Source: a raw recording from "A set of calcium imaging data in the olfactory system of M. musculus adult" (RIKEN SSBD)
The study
Two-photon GCaMP imaging of the adult mouse olfactory system (sensory neuron cell bodies, their axon terminals in glomeruli, and mitral/tufted cells), comparing activity during nasal airflow and during odors at several dilutions.

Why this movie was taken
It is one of many recordings, mostly narrow strips scanned at about 28 Hz to follow single sniff cycles. A living, tracheotomized mouse; olfactory bulb mitral/tufted cells expressing GCaMP3 (brighter when calcium rises), inferred to be dendrites in glomeruli. Odor: ethyl hexanoate 1:100 (inferred from the file label) for 12 s; artificial sniffing, one cycle per 0.6 s (inferred). Stimulus times are not recorded; onset at about 55 s, so an end near 67 s, is inferred from other trials. Both panels show the same 354 x 24 µm strip, 0.66 µm per pixel. Top: fluorescence, lightly smoothed. Bottom: dF/F against the mean of 48-53 s, blurred 4 µm: black no change, red +30%, yellow +80%, white +150% or more, blue -25%, cyan -50%. 291 frames, 0.096 s apart, each the mean of 3 scans, cover 48.0-75.9 s of an 81 s recording. No motion or bleaching correction, so drift or focus shifts can mimic signal.

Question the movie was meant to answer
Does fluorescence change around the odor period, where along the strip, and with what timing relative to the odor and sniff cycle?

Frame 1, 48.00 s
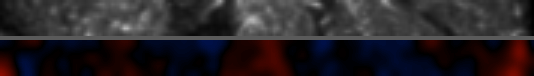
The strip crosses the input layer of a mouse olfactory bulb, where the dendritic tufts of mitral and tufted cells probably fill several neighbouring glomeruli. GCaMP3 shows these as textured, glomerulus-sized patches of neuropil, separated by dim gaps that may hold vessels or unlabelled periglomerular cells; brighter spots and the oblique streak in one gap could be dendrites or somata.

In other work, each glomerulus collects axons from sensory neurons expressing one odorant receptor. Their glutamate depolarizes the tufts, and calcium enters through voltage-gated channels and NMDA receptors, while periglomerular and short-axon cells inhibit both axon terminals and tufts. Airflow alone can also drive this circuit, because many sensory neurons respond to pressure. Here a pump draws air through the nose about every 0.6 s, and ethyl hexanoate, expected near 55 s, will test which glomeruli respond and whether they follow each sniff.

The tissue is now at rest, before odor. The central glomerulus sits slightly above its own 48–53 s mean and neighbouring neuropil slightly below, all mild departures. The central rise follows the patch's outline, so it may be spontaneous or airflow-driven dendritic calcium, but one frame cannot separate that from noise. The stronger signal at the strip's ends is more likely motion at the edges.

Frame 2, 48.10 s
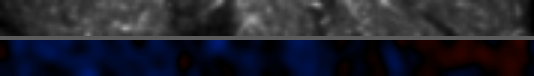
The tufts remain at rest, and the slight rise over the central glomerulus has gone within about 0.1 s, leaving that neuropil about 3% below its baseline. This does not rule out a small airflow-driven calcium signal. GCaMP3 fell with a decay time of roughly 0.2 s in heart-muscle cells (PMC4630588), so the tail of a rise of only a few percent could fade this quickly as a sniff cycle ends.

The neuropil left of centre and the dim gap beside the central glomerulus have dipped slightly together, while the glomerular neuropil at the far right sits mildly above baseline. A dip shared by tissue with and without much labelled dendrite could be small brain movement with each pump stroke, or a falling phase of weak airflow drive; it does not single out inhibition of particular tufts. Any sniff-locked signal will have to recur every 0.6 s in the same glomerulus to stand out from this flicker.

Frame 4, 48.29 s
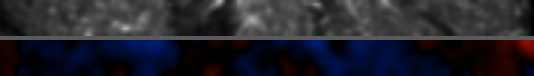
The tufts are still at rest, with no glomerulus-wide calcium rise yet. The central glomerulus dips as a whole to about 6% below its baseline at 48.19 s and is back near zero by 48.29 s, while the left neuropil dips alongside it. Because the whole patch moves together, photon noise alone is a poor explanation; a trough between two airflow-driven inputs or slight tissue movement would fit better. The neuropil just right of the central glomerulus drifts slightly down later, by 48.29 s.

The far-right neuropil has stayed a few percent above baseline for about 0.2 s, though by now the rise has weakened over most of the patch and is strongest at the strip's edge. That persistence would suit GCaMP3's slow decay after a small airflow-driven input, but the retreat to the edge favours movement. The interval covers only about a third of a sniff cycle, so it cannot test for sniff locking.

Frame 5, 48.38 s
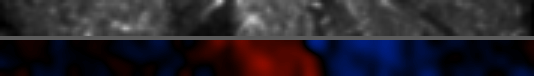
The tufts of the central glomerulus now appear to be taking in calcium together. Within about 0.1 s, GCaMP3 fluorescence rises from near baseline to about 11% above it on average, and about 15% in the brightest part, across the whole patch and stopping sharply at its right border. Shared glutamate input from the glomerulus's sensory axons would recruit its tufts this way. With odor still about 7 s off, the drive is probably airflow or spontaneous activity. Tissue movement remains possible, especially as the dim gap to the left brightens weakly too, though dendrites within the gap could also explain that.

The slight rise at 48.00 s could have been the tail of a previous sniff response. If so, another rise is due near 49.0 s.

The neuropil to its right stays mildly below baseline, but dipped before this rise, so lateral inhibition is not shown. The far-right elevation has gone, and it was too small to assign to calcium or movement.

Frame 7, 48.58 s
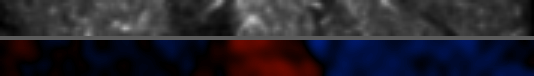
The tufts of the central glomerulus are holding their calcium rise. GCaMP3 stays up across the patch for at least 0.2 s, is strongest at 48.48 s at about 13% above baseline, and by 48.58 s has eased to about 8%, most clearly in its upper right part. A shared rise and early decline that respect the glomerulus's right border strengthen the case for a brief volley of synaptic input over noise or movement, since the tuft texture has not visibly shifted. The gap to its left brightens and fades alongside by a few percent, perhaps through slight tissue movement or dendrites crossing the gap.

If a sniff drives this, the next peak should come near 49.1 s. The baseline averages over such cycles, so the earlier dip could simply be the trough between sniffs.

The neuropil to the right remains slightly low, and by 48.58 s the far-right glomerulus has dipped too. That could be lateral inhibition, a different sniff phase, or a slight focus shift; its small size leaves all three open.

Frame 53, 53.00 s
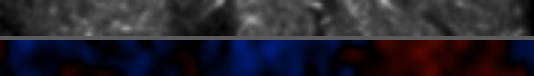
The tufts are still in their pre-odor state, and their calcium is rhythmic, probably driven by airflow. The central glomerulus peaks every 0.6 s from 48.48 to 52.62 s, seven cycles in a row, with peaks varying from just below baseline to 23% above it. Over the latest cycle it climbs from a trough about 14% below its mean at 52.33 s to about 16% above at 52.62 s, then falls below its mean by 52.91 s.

The neuropil just to its right peaks later, near 52.7–52.8 s, and the far-right tissue is still slightly raised at 53.00 s while the central tufts are low. This lag suggests that neighbouring glomeruli fire at different sniff phases, through differences in receptor input or local inhibition. It also makes sniff phase a better explanation than lateral inhibition or noise for the earlier opposite swings. The left neuropil and the dim gap ripple by only 2–3% at the same rate, nearly in step with the central tufts. Pump-linked movement may add that much, but it would not readily give the threefold larger central cycle or the ordered lag.

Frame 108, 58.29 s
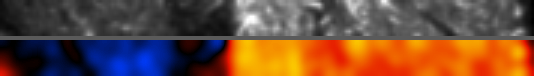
Odor has excited every glomerulus in the strip, and the left one has already shut off; ethyl hexanoate probably activates the receptors feeding all of them. GCaMP3 passes 30% above baseline first in the left glomerulus at 55.26 s, then in the central at 55.37 s, the far-right neuropil at 55.50 s and the nearer right-hand neuropil at 55.60 s. The left tufts reach about 115% at 55.89 s, then decay smoothly below baseline by about 57.6 s, one oblique dendrite fading more slowly, and stand about 12% low at 58.29 s. So brief a response to continuing odor suggests that their sensory input adapts or blocks, or that interneurons silence them.

The central tufts peak near 130% at 56.27 s and the right-hand neuropil at about 90–120% at 56.3–56.4 s. Both then ripple with each sniff: in the latest cycle the central glomerulus peaks near 103% at 58.00 s, and the right-hand neuropil near 60–65% at 58.10 s, from troughs of about 70% and 40%. The right still lags by about 0.1 s, so odor adds drive to an existing sniff-phase difference. Both stay well above rest at their troughs, through continued input, GCaMP3's slow decay, or both. Movement cannot explain rises this large that respect glomerular borders.

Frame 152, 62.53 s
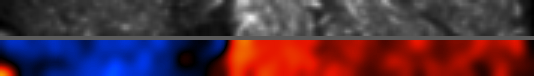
The tufts are still being driven by each sniff about 7.5 s after the inferred odor onset, but their response has weakened, more in the right-hand neuropil than in the central glomerulus. Central GCaMP3 now cycles between about 35–45% and 75–80% above baseline, having peaked at about 103% near 58 s. The right-hand neuropil swings between about 15–20% and 35%, roughly half its peak of 60–65% near 58.1 s. The central tufts keep an unchanged swing of about 35% per sniff, so most of their loss is in the sustained calcium between sniffs. Receptor adaptation in sensory neurons, presynaptic inhibition of their axons and synaptic depression could all contribute, as could falling odor concentration. The right-hand neuropil still trails by about 0.12 s, so adaptation has not altered its sniff phase.

The left glomerulus stays about 15% below baseline throughout, with almost no sniff ripple. Its baseline included airflow-driven calcium, so lost input or sustained inhibition could both hold it low; slow focus drift or bleaching could also contribute. In other work, suppressed mitral/tufted calcium nearly always came with reduced glutamate input to the same glomerulus (PMC8059884), which makes lost input the likelier cause.

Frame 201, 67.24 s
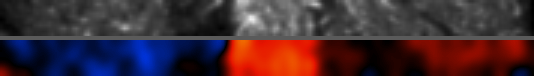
The central tufts are still being driven with every sniff about 12 s into the odor, but their excitation has declined a little further. Their GCaMP3 signal now cycles between roughly 27–30% and 60–65% above baseline, peaking near 66.95–67.05 s. The right-hand neuropil has lost most of its sustained calcium, falling almost to baseline at 66.86–66.95 s and recovering to only about 10–20% by 67.14 s, mainly on its far side. Its lag is still about 0.12 s, so adaptation or inhibition has reduced its response without changing its sniff timing.

The left glomerulus regains a sniff rhythm while still mostly below baseline. Its ripple grows over the last few seconds, with brief peaks at 65.70, 66.28 and 66.95 s that lift it from about 12–15% low to within a few percent of baseline, each slightly ahead of the central peak. Input is probably returning to some of its dendrites, including the curved process that brightens at the same moments. Pump-linked movement is a poorer explanation, because the dim gap beside it ripples no more than before. Bleaching or constant inhibition cannot produce these rises. The inferred odor end near 67 s is too recent to show any offset effect.

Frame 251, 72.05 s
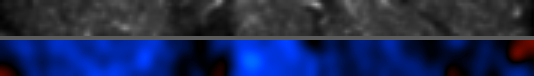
The tufts have lost their odor-driven calcium, as expected if ethyl hexanoate has cleared. Central GCaMP3 falls from about 60% above baseline at 67.05 s through baseline near 67.6 s, where the next sniff peak fails to appear, to about 25% below by 68.3 s. It then stays 20–28% low, below even its pre-odor troughs.

The nearer right-hand neuropil instead dips to about 9% below baseline at 67.53 s and rebounds to 4–7% above between 68.1 and 69.2 s before sinking to about 10% below. The far-right neuropil drops straight to about 12% below and partly recovers. This split suggests two glomeruli, one with a brief off-response, perhaps a rebound from inhibition. The left glomerulus loses its sniff ripple and settles about 20% low.

The baseline included airflow-driven calcium, so lost sniff drive would lower the signal. The central tufts keep a faint cycle on the old 0.6 s schedule, with small rises at 71.2 and 71.86 s, so airflow is probably still running and the response to it is blunted. Adapted sensory neurons, lingering inhibition or afterhyperpolarization could do this. Bleaching or slow focus drift may deepen the dips, but neither explains the abrupt fall or the local rebound.

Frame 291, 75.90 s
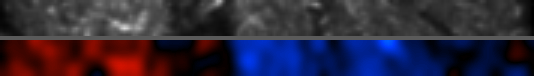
The left glomerulus recovers and becomes the most active part of the strip by about 9 s after the inferred odor end, while the odor-excited central tufts remain low. Its signal climbs from about 17% below baseline at 72.05 s, first along a few processes, crosses baseline near 74.2 s and reaches about 10% above, with the brightest processes near 30%. The rise comes in small steps at 74.26, 74.84 and 75.42 s, in time with the central peaks, so returning sniff drive probably carries part of it. The tufts may also be rebounding after release from inhibition, or receiving delayed odor-off input. The processes brighten without clear sideways movement, and the tuft pattern resembles the pre-odor one, so a change in focal depth is a weaker explanation.

The central tufts are cycling more strongly again, from about 7% below baseline at 75.42 s to 20% below at 75.80 s. This peak falls about 14 sniffs after the one near 67.0 s, so airflow is probably running and drives them from a still-depressed level. The nearer right-hand neuropil stays about 10–15% low, while the far-right neuropil is within about 5% of baseline. Bleaching cannot explain a left-side dip that reverses.

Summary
Sensory axons sharing one receptor type drive the mitral/tufted dendrites of each glomerulus, while local interneurons restrain them. Before odor, central tuft GCaMP3 cycled every 0.6 s, peaking at up to 23%, probably with airflow, and the right-hand tufts lagged by 0.1–0.2 s. Odor excited the glomeruli in order: left (30% above baseline at 55.26 s), central (55.37 s), far right (55.50 s), nearer right (55.60 s).

The left tufts burst to about 115% at 55.89 s, fell below baseline by 57.6 s and stayed about 15% low. The central tufts peaked near 130% at 56.3 s and followed every sniff, with peaks of about 103% at 58 s, 78% at 62 s and 62% at 67 s; the right-hand response faded faster. After odor the central tufts dropped to about 25% below baseline and the nearer right-hand neuropil briefly rebounded. The left glomerulus recovered from about 72 s and ended about 10% above baseline.

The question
Largely answered. Fluorescence changes around the odor everywhere except the dim gap, differently in each glomerulus. Three repeat trials show the same order of onset, left burst and suppression, fading right-hand response, offset fall and late left recovery. Onset varies between trials by about 0.5 s, less than one sniff, but response onset to central offset always spans about 12.3 s, matching a 12 s odor. Cycling at 1.66 Hz is present before and during odor and weakly afterwards; during odor the right-hand neuropil lags the central by about 0.12 s. The gap ripples by 2–3% at that rate in every epoch, so sniff-rate changes that small may be pump-linked movement. Stimulus and sniff times are inferred and there is no blank, so an effect of odor cannot be separated from one of opening the valve, nor exact phase from the true sniff. Slow dips remain open to focus drift or bleaching; the large bounded rises do not.

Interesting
1. The left glomerulus responds first, bursts for two seconds, then is suppressed while odor continues. Its sensory neurons may be the most sensitive here and adapt or enter depolarization block, or interneurons may silence the tufts. The sequence is near certain; the mechanism is a guess. In other work, suppressed mitral/tufted calcium nearly always came with reduced glutamate input (PMC8059884), which favours lost input. Lower concentrations and imaging of axon terminals or glutamate would test this.

2. Neighbouring glomeruli keep their sniff phases as their response sizes change. The right-hand lag hardly changes while its response falls from about 90–120% to 20%, and late in the odor a returning left ripple leads the central by about 0.05 s. Input latency or local inhibition could set phase. I am confident of the lags; recording airflow and varying sniff rate would test the cause.

3. Offset effects differ by glomerulus: a one-to-two-second rebound in the nearer right-hand neuropil, deeper suppression then recovery in the left, and a blunted airflow response in the central tufts. Their recurrence argues against chance drift, but I have low confidence in the causes. Varying odor duration, with a blank trial and an activity-independent marker, would show whether each follows odor removal.

